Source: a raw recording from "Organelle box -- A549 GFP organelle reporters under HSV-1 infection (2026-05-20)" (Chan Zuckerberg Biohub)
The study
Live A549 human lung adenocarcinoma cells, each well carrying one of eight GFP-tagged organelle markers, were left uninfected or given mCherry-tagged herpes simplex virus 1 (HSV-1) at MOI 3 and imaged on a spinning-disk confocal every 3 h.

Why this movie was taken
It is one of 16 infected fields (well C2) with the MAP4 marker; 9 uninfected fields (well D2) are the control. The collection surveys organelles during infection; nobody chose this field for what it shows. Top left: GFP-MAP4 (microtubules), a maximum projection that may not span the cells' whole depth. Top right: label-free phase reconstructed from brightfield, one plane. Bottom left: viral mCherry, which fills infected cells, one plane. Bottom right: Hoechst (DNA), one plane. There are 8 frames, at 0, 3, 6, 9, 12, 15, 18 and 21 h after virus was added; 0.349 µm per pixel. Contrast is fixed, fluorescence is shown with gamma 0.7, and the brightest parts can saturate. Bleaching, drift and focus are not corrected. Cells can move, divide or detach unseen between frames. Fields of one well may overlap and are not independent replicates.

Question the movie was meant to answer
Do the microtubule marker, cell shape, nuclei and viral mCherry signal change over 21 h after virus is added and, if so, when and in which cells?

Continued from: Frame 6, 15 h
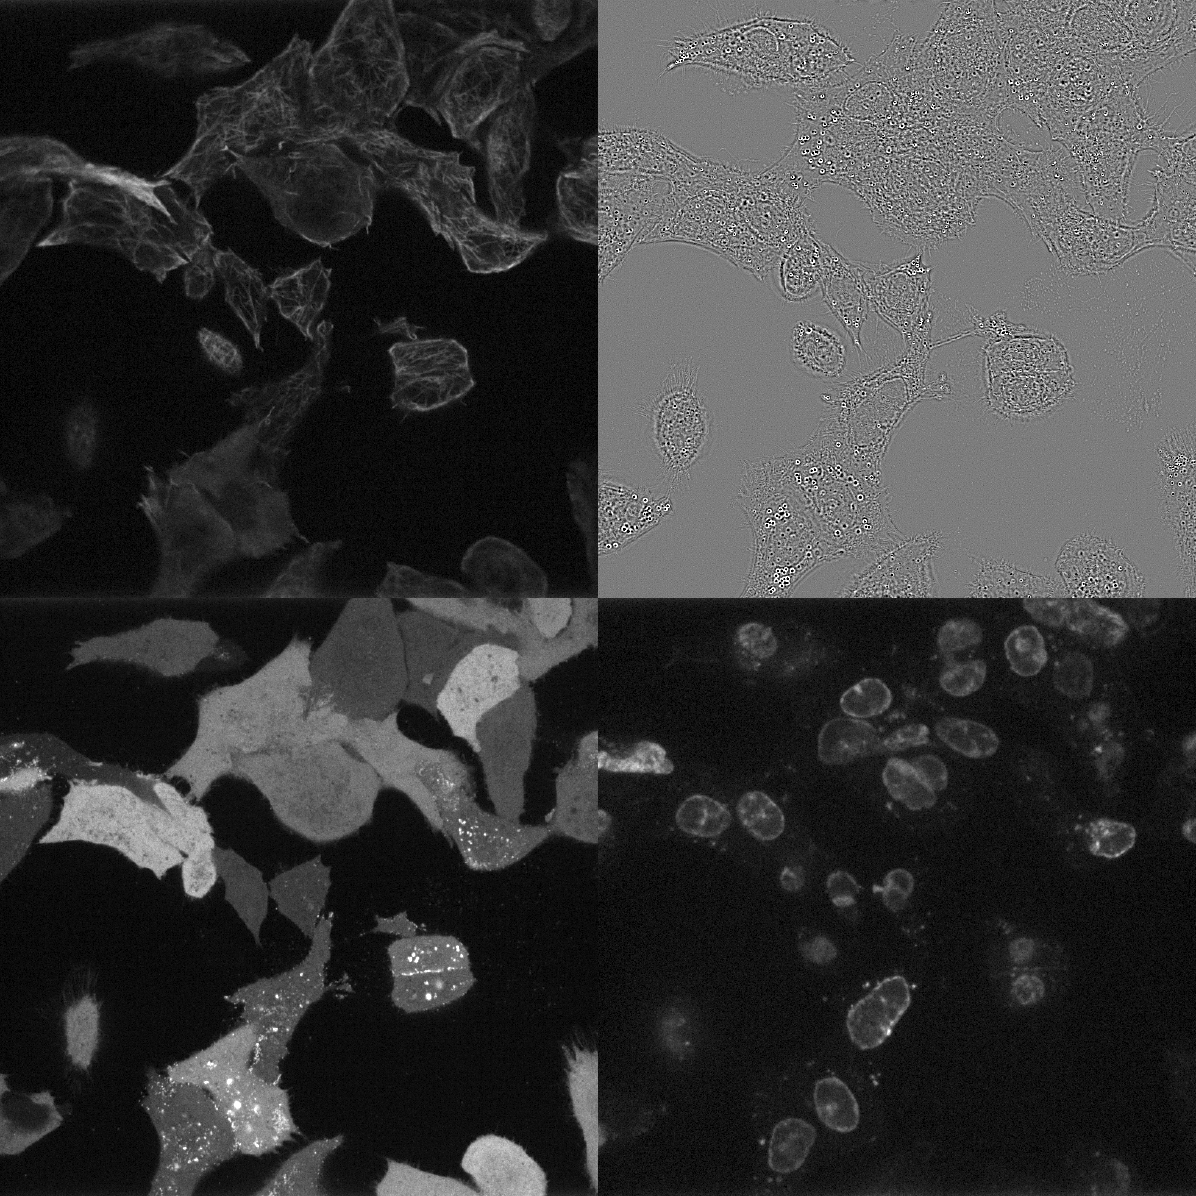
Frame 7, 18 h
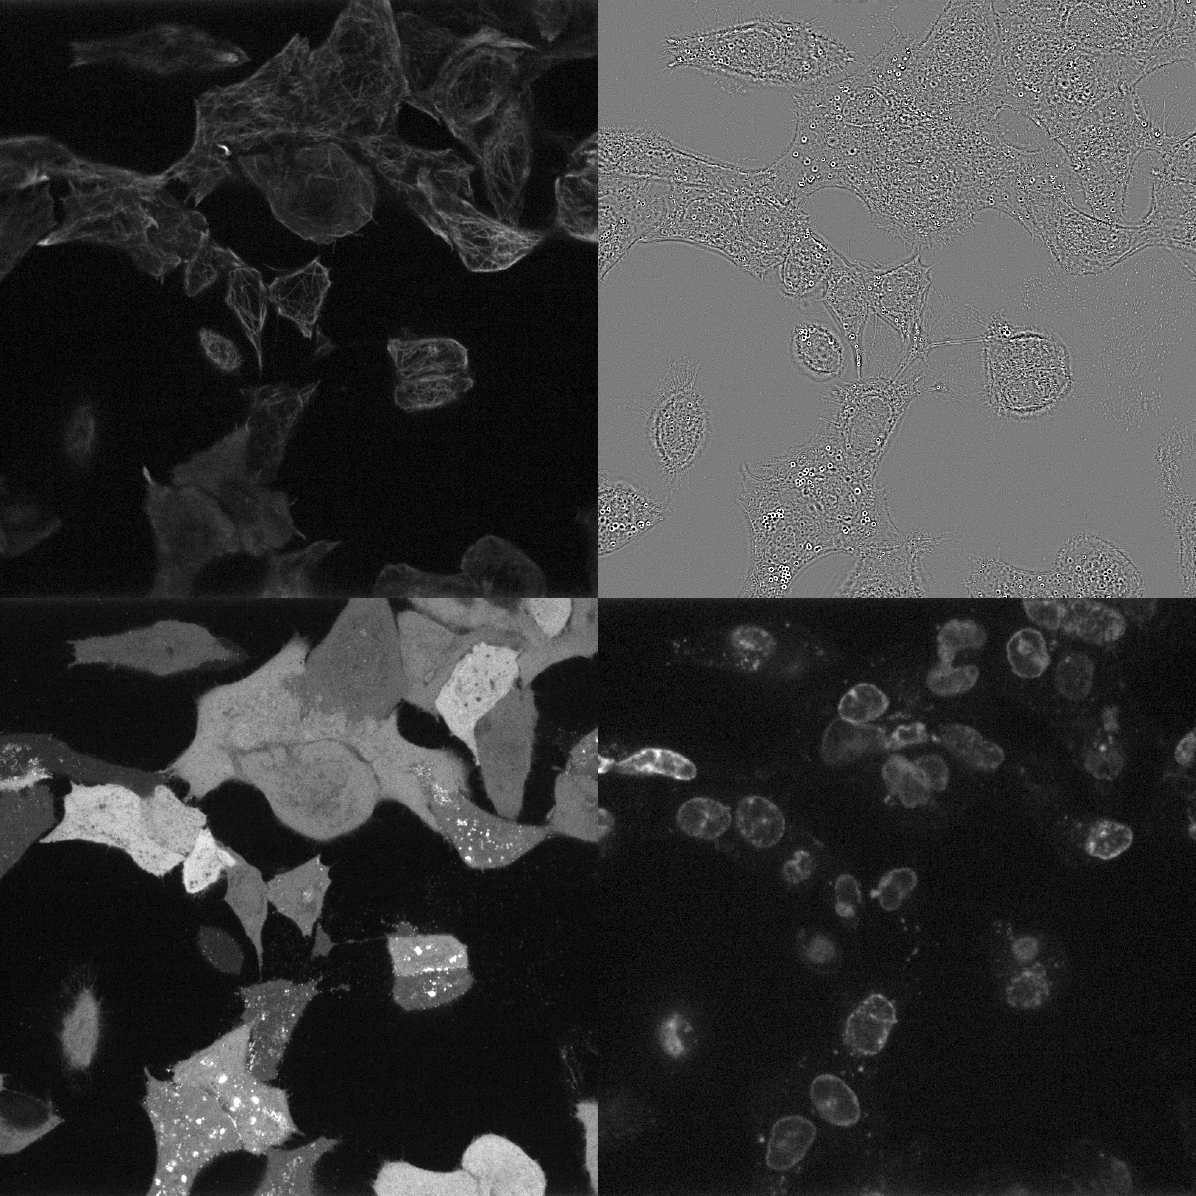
Infected cells keep raising viral gene expression while late shape changes accumulate. mCherry about doubles in the probable daughter cells, which keep clear filaments, and becomes faintly visible in the small isolated oval cell below them. So late an onset makes secondary spread more plausible, without excluding slow primary infection.

The fusion idea I raised at 15 h weakens for those pairs: the upper cell of the small right-hand pair now outshines its partner about twofold, and MAP4 shows two separate outlines. The small cell beside the left pair has likewise overtaken its neighbours. The lower-central pair's levels have nearly converged, which rising expression could explain.

The long central cell has lost its upper arm, leaving a small mCherry-positive fragment, and its nucleus is shorter and rounder, probably because tension fell with retraction; a thin mesh persists. Retraction fibres mark where a right-edge cell has withdrawn. In the long cell above the left pair, Hoechst now forms a bright rim around a paler interior, suggesting replication compartments despite weak, almost flat mCherry, although focus may contribute. The cell beneath the arch shows a few filaments over a diffuse background, while the arch still keeps its mesh.

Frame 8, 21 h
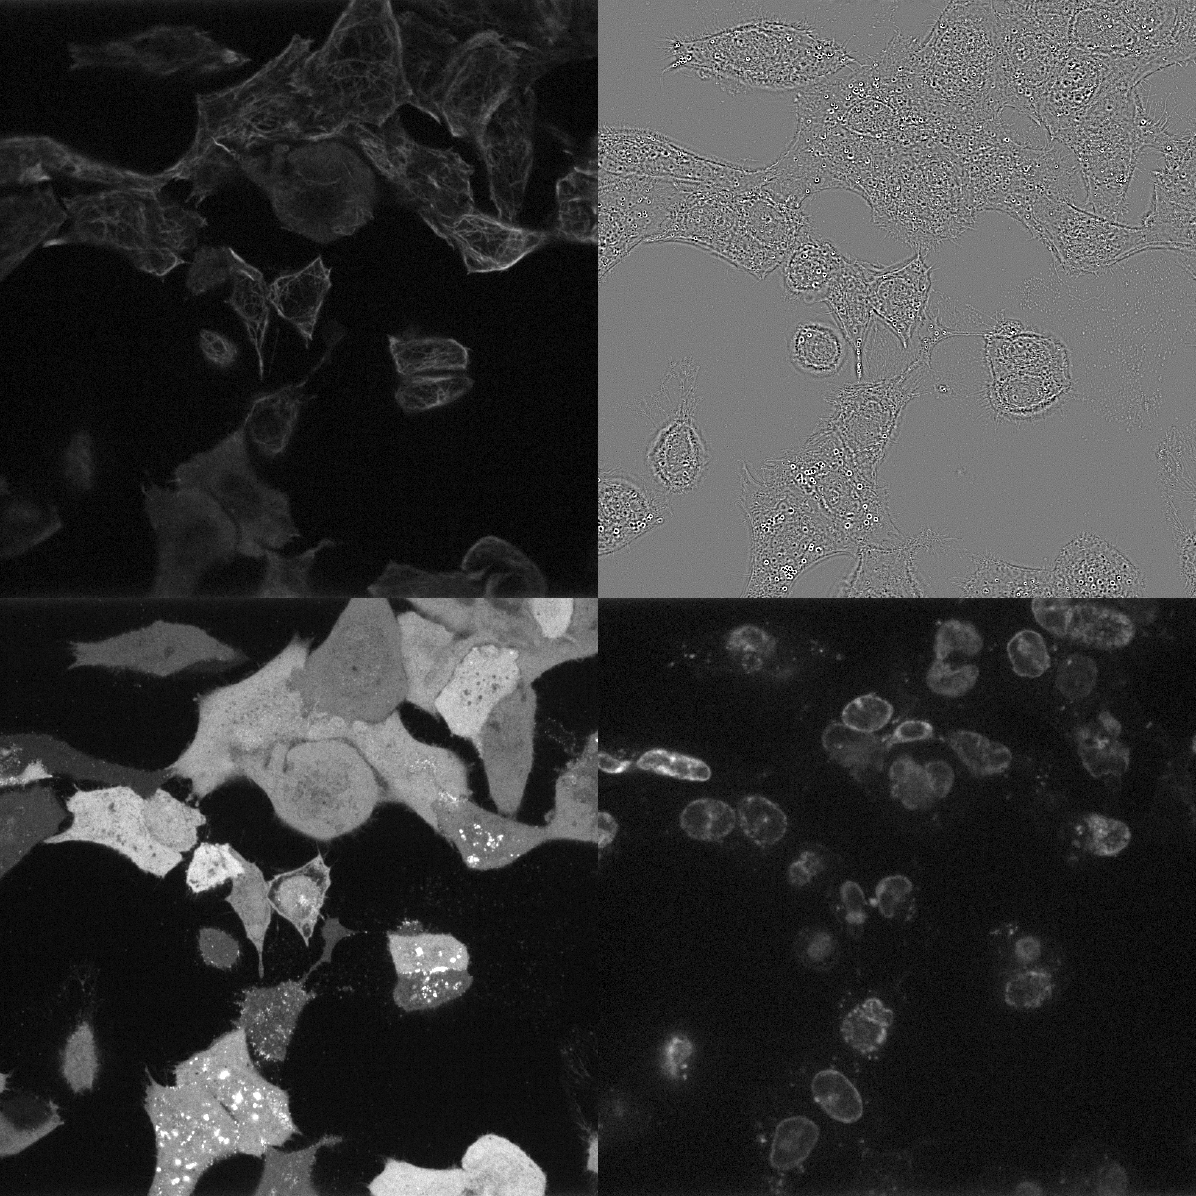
Late infection is now collapsing individual cells while mCherry keeps rising in many others, including the arch and the isolated oval cell, which is rounder. The long central cell's remaining filaments have drawn into a cage around its nucleus, whose Hoechst rim is now uneven and clumped; its small mCherry puncta persist. The small cell beside the left pair has compacted and lost its clear MAP4 filaments, while the lower-left cell has shifted about 10 µm, leaving retraction fibres.

In the right probable daughter cell, mCherry marks the edge and a rounded centre, separated by a darker zone. Swollen cytoplasmic compartments may exclude the reporter, though a height change in this single plane could contribute. Its filaments remain.

Beneath the arch the last filaments have nearly gone, leaving diffuse MAP4, and the right-hand member of the left pair has also become largely diffuse. The arch and the other member stay filamentous in the same projection, so focus or bleaching alone is an unlikely cause. Infection is widespread, but microtubule loss remains selective and most cells have not rounded.

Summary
HSV-1 delivers its DNA to the nucleus, where genes are expressed in a cascade. In other work, capsids travel there along microtubules, and replication compartments displace host chromatin (PMC6832731). mCherry is absent at 0 h and barely detectable in three A549 cells at 3 h, when some dark cells have also retracted or rounded. By 6 h about ten cells express mCherry at differing levels, several positive nuclei have Hoechst rims around pale interiors, as replication compartments would produce, and cells lose about a fifth of the area they cover. By 12 h most cells are positive, through slow primary infection, secondary spread or both. A round, mCherry-dark cell probably divided between 6 and 9 h; its likely daughters turned positive by 12 h. The arch, with at least four nuclei in one evenly filled outline, is probably fused cells.

Microtubule fate differs between cells. MAP4 turns diffuse in the lower-central cell by 6 h, in its partner and the cell beneath the arch by 15 h, and in two more cells by 21 h. The long central cell loses its arms from 15 h and keeps only a perinuclear cage at 21 h. The arch and upper-right cell keep filaments throughout despite rising mCherry. A few cells round or contract late, but most stay spread.

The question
Mostly answered for timing, partly for cause. mCherry is absent at 0 h, faint in three cells at 3 h, clear in about ten at 6 h, in most at 12 h and brighter in many by 21 h; two uninfected fields show none. Nuclear rims appear in several positive cells from 6 h, are common by 12 h, and are not evident in the uninfected fields. The largest loss of cell cover, from about 60% to 48% of the field, falls between 3 and 6 h and recurs in another infected field, whereas uninfected cells spread to fill their gaps and their nuclei increase in number. Infection is therefore the likely cause of the overall retraction, but in single cells, especially those dark at 3 h, it remains unproven. Filaments are lost in particular cells, not across the field. MAP4 also dims in uninfected fields, so general dimming is not evidence of infection. Hoechst falls by over half by 9 h and then levels off, against a drop of about a quarter to a third over 21 h in the uninfected fields, so displaced or diluted chromatin may add to bleaching and focus.

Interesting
1. Microtubule loss does not track mCherry onset or level: the lower-central and upper-right cells were both positive at 3 h and similarly bright at 6 h, yet only the first lost its filaments. Viral ICP0 can dismantle microtubules (PMC2882321); its cytoplasmic level or the cell's state may decide. The contrast is clear, the cause unknown. Tubulin staining would separate polymer loss from MAP4 release; an ICP0 label would test the cause.

2. Bright mCherry puncta form in only some cells and enlarge in the lower-central pair. In two neighbours, the lower-central partner and the upper cell of the right-hand pair, they were visible at 9 h before strong diffuse mCherry, which favours material taken from adjacent cells over aggregates made inside. Their presence is certain, their identity is not. Lysosome and capsid labels, or mixing infected cells with marked uninfected ones, would discriminate.

3. mCherry appeared late in the probable daughter cells (12 h) and the isolated oval cell (18 h), after nearby cells were already infected. Division may accompany delayed or missed primary infection, followed by spread. The timing is fairly sure, the division probable, the link speculative. Faster imaging with lineage tracking, and neutralising antibody added after entry, would test it, although direct cell-to-cell spread may escape antibody.

